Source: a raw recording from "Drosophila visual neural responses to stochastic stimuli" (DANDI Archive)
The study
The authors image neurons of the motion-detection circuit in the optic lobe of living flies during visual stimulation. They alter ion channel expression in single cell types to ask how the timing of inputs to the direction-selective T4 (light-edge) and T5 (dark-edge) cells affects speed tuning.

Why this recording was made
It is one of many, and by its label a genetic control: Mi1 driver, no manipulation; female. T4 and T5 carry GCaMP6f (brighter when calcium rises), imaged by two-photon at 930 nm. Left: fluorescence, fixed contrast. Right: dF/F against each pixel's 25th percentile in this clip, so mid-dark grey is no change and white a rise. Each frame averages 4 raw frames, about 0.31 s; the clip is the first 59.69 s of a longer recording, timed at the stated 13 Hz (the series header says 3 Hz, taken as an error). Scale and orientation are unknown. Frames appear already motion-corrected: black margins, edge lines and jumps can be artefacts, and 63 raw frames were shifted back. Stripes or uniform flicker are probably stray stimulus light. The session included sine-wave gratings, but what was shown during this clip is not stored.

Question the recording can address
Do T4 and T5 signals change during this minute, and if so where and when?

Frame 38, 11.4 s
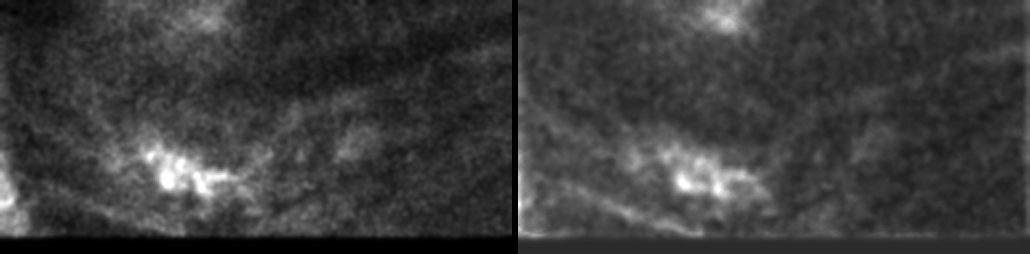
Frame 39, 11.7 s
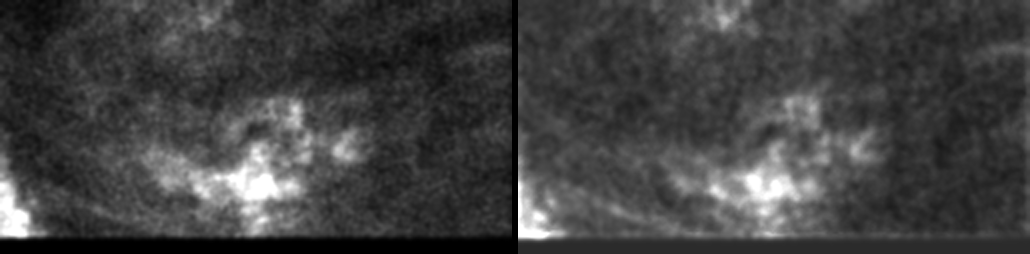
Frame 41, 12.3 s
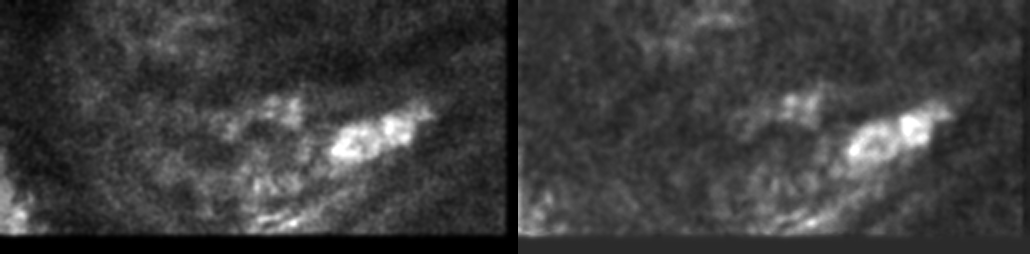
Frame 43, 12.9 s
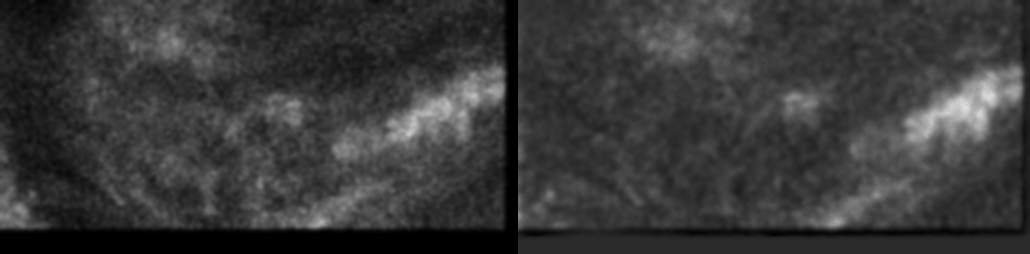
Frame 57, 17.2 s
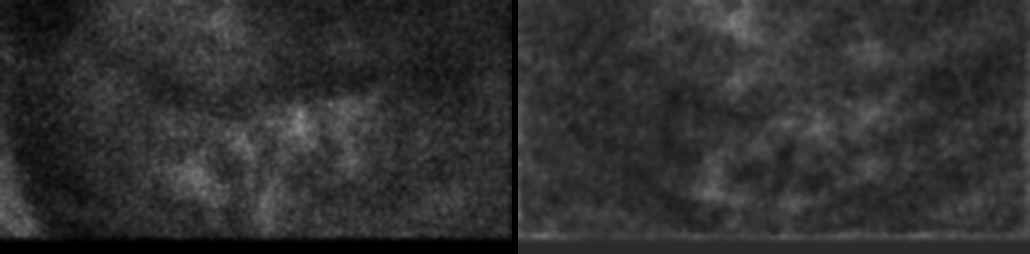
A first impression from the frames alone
A lower strip may carry its own companion wave in both directions. Seen in frames: during the first outward sweep a thin lower line is raised on the inner side at 11.4 s, in mid-field at 12.3 s and farther out at 12.9 s. During the second inward sweep the lower outer corner is raised at 45.8-46.2 s and a lower inner strip at 47.1 s. The notes discuss the strip only at single moments and discount lower-border signal. Inference: a second retinotopic sheet may view the same edge. If it truly responds in both directions, a dendritic layer is one candidate, because the dendrites of all four subtypes intermix while the axons are sorted by direction. Correction-edge brightening and sharp-frame visibility weaken this.

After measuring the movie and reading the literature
One fly's strip follows sweeps in both directions
In one fly, a thin strip beside the motion-detecting terminals lit up in a moving wave for sweeps in both directions with no measurable preference, possibly because it holds fibres or dendrites of the same cells before they are sorted by direction.

Three needed tests could not be run: a marker or T4-only/T5-only driver to name the structure, a stimulus record to name each sweep, and repeats of each sweep type in this excerpt. The full strip test was run in one fly only; simpler tests in three others did not establish a repeat.

T4 and T5 terminals fill four lobula plate layers, one per direction. The reader proposed that a thin lower strip carries a wave both ways. In this fly it does: 4 of 4 sweeps exceed their shifted-time controls, also with 32 px masked. The upper and middle layers prefer opposite directions (indices about -0.5 and +0.3 to +0.5), while the strip is near zero in 2 of 2 pairs (+0.10 and +0.03). The sweeps occur at the same times in three other flies, so they follow the stimulus.

Some measurements are weaker. Without alignment, the outer strip passes its control maximum in 3 of 4 sweeps and the inner strip in 1 of 4. A wrong-way alignment also exceeds the control in three sweeps, though it is below the right-way value in all four. The strip is somewhat brighter in blurred frames (r = -0.31). The reader's single strip is several lines with different preferences.

The strip lags going outward and leads going inward in 2 of 2 pairs. Glow predicts no lag and delay predicts one sign, so its map is probably displaced along the band. Only one of four sweeps shows a clear dip between band and strip, so glow may add to the others.

Could processing have produced this? Each frame averages four raw frames (0.31 s), so lags of 0.6 to 1.2 frames are close to the sampling step and misregistered frames smear thin lines. Averaging alone would not reverse the sign of the lag. Restored frames 83-86 and 148-152 fall within O2 and I2, which makes the O1/I1 pair the safer one. Gamma and smoothing alter amplitudes. The clip is 780 of 12762 raw frames, with one sweep of each kind.

The mechanism is inferred. Electron microscopy places uncrossed T4 bundles and T5 sheets beside the lobula plate (PMC6797552), where unsorted subtypes would respond in both directions. Lamellae seen by eye favour fibres, but background-subtracted lines in another fly mostly fail and a region beside a line in a third responded more than the line. A dendritic layer therefore remains open. What is left as new is the bidirectional, displaced wave in one fly. The source paper could not be opened.

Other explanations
1. T5 dendrites in lobula layer 1, the reader's idea (about 0.3, counted in the 0.75). For: unsorted subtypes would also give a bidirectional map; left strip favours the second pair. Against: line-like look, and the right strip responds to both pairs, which counts only if the pairs differ in polarity (untested).
2. Glow from the main band (about 0.15 as a full account). For: amplitude falls smoothly with depth in O1 and O2, and I2 has hardly a dip; a mixture of glows from opposed layers could mimic zero preference. Against: I1 dips to 0.53 at depth 0.8 and rises to 0.80 at 1.1 (1 of 4 sweeps); lag sign reverses in 2 of 2 pairs, where glow predicts none.
3. Correction edge or focus (about 0.1). For: frames 83-86 and 148-152 were strongly shifted, so O2 and I2 are less secure; r = -0.31 with sharpness; image state differs between events. Against: survives a 32 px mask in 4 of 4 and frame-mean removal.
4. A delayed companion wave: disfavoured, since delay would have one sign.

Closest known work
Nearest: PMC6797552 (opened in passages), electron-microscopy anatomy of the second optic chiasm. T4 fibres run in bundles between medulla and lobula plate without crossing, T5 fibres in sheets between lobula and lobula plate. It predicts the order of the map; it has no activity in the passages read. Left as new: a bidirectional calcium wave in that place in one fly, and its offset from the terminals.
PMC5737883 (opened in passages): calcium imaging of T4 and T5 dendrites, using a driver for nearly only subtype c. Same cells; differs in subtype restriction and in showing tuned dendrites.
PMC7069908 (opened in passages): review; terminals sorted into four layers, T4 for light and T5 for dark edges.
PMC5582866 (opened in passages): layer 1 most frontal, front-to-back; layer 2 back-to-front. Consistent with the two opposed layers here.
PMC5047565 (opened in passages): maps of terminals, including regions active for more than one direction; not a fibre strip.
PMC7655108 (opened in passages): T4 dendrites in medulla layer 10, T5 in lobula layer 1.

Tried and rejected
One continuous strip: rejected, its parts leave the field and differ. Edge artefact as a full account: rejected by masks in 4 of 4 sweeps. Time delay: rejected by lag sign in 2 of 2 pairs. Focal plane as cause of the corner's pair preference: not excluded; structure similarity was inconclusive (I1 0.45 v 0.43 to the two references).
Fibre separation in other5, not established. Horizontal line raw O1 -13.5, O2 60.8, I1 41.4, I2 57.6 (null max 45.0), but background-subtracted 40.8 and 43.7 for O2 and I2 fall below the 95% level of 44.9. Vertical strand raw O2 66.0, I2 74.2 (max 50.6), subtracted 23.4 and 1.6 (max 17.9). Left horizontal line passes only in O1 raw (31.6; max 13.0), and fails subtracted (6.2; 95% 10.1). Oblique line subtracted 4.1, 5.1, 8.4, 3.9 for O1, O2, I1, I2 (95% 8.3). The other6 O2 window was contaminated by a later response at frames 82-110.

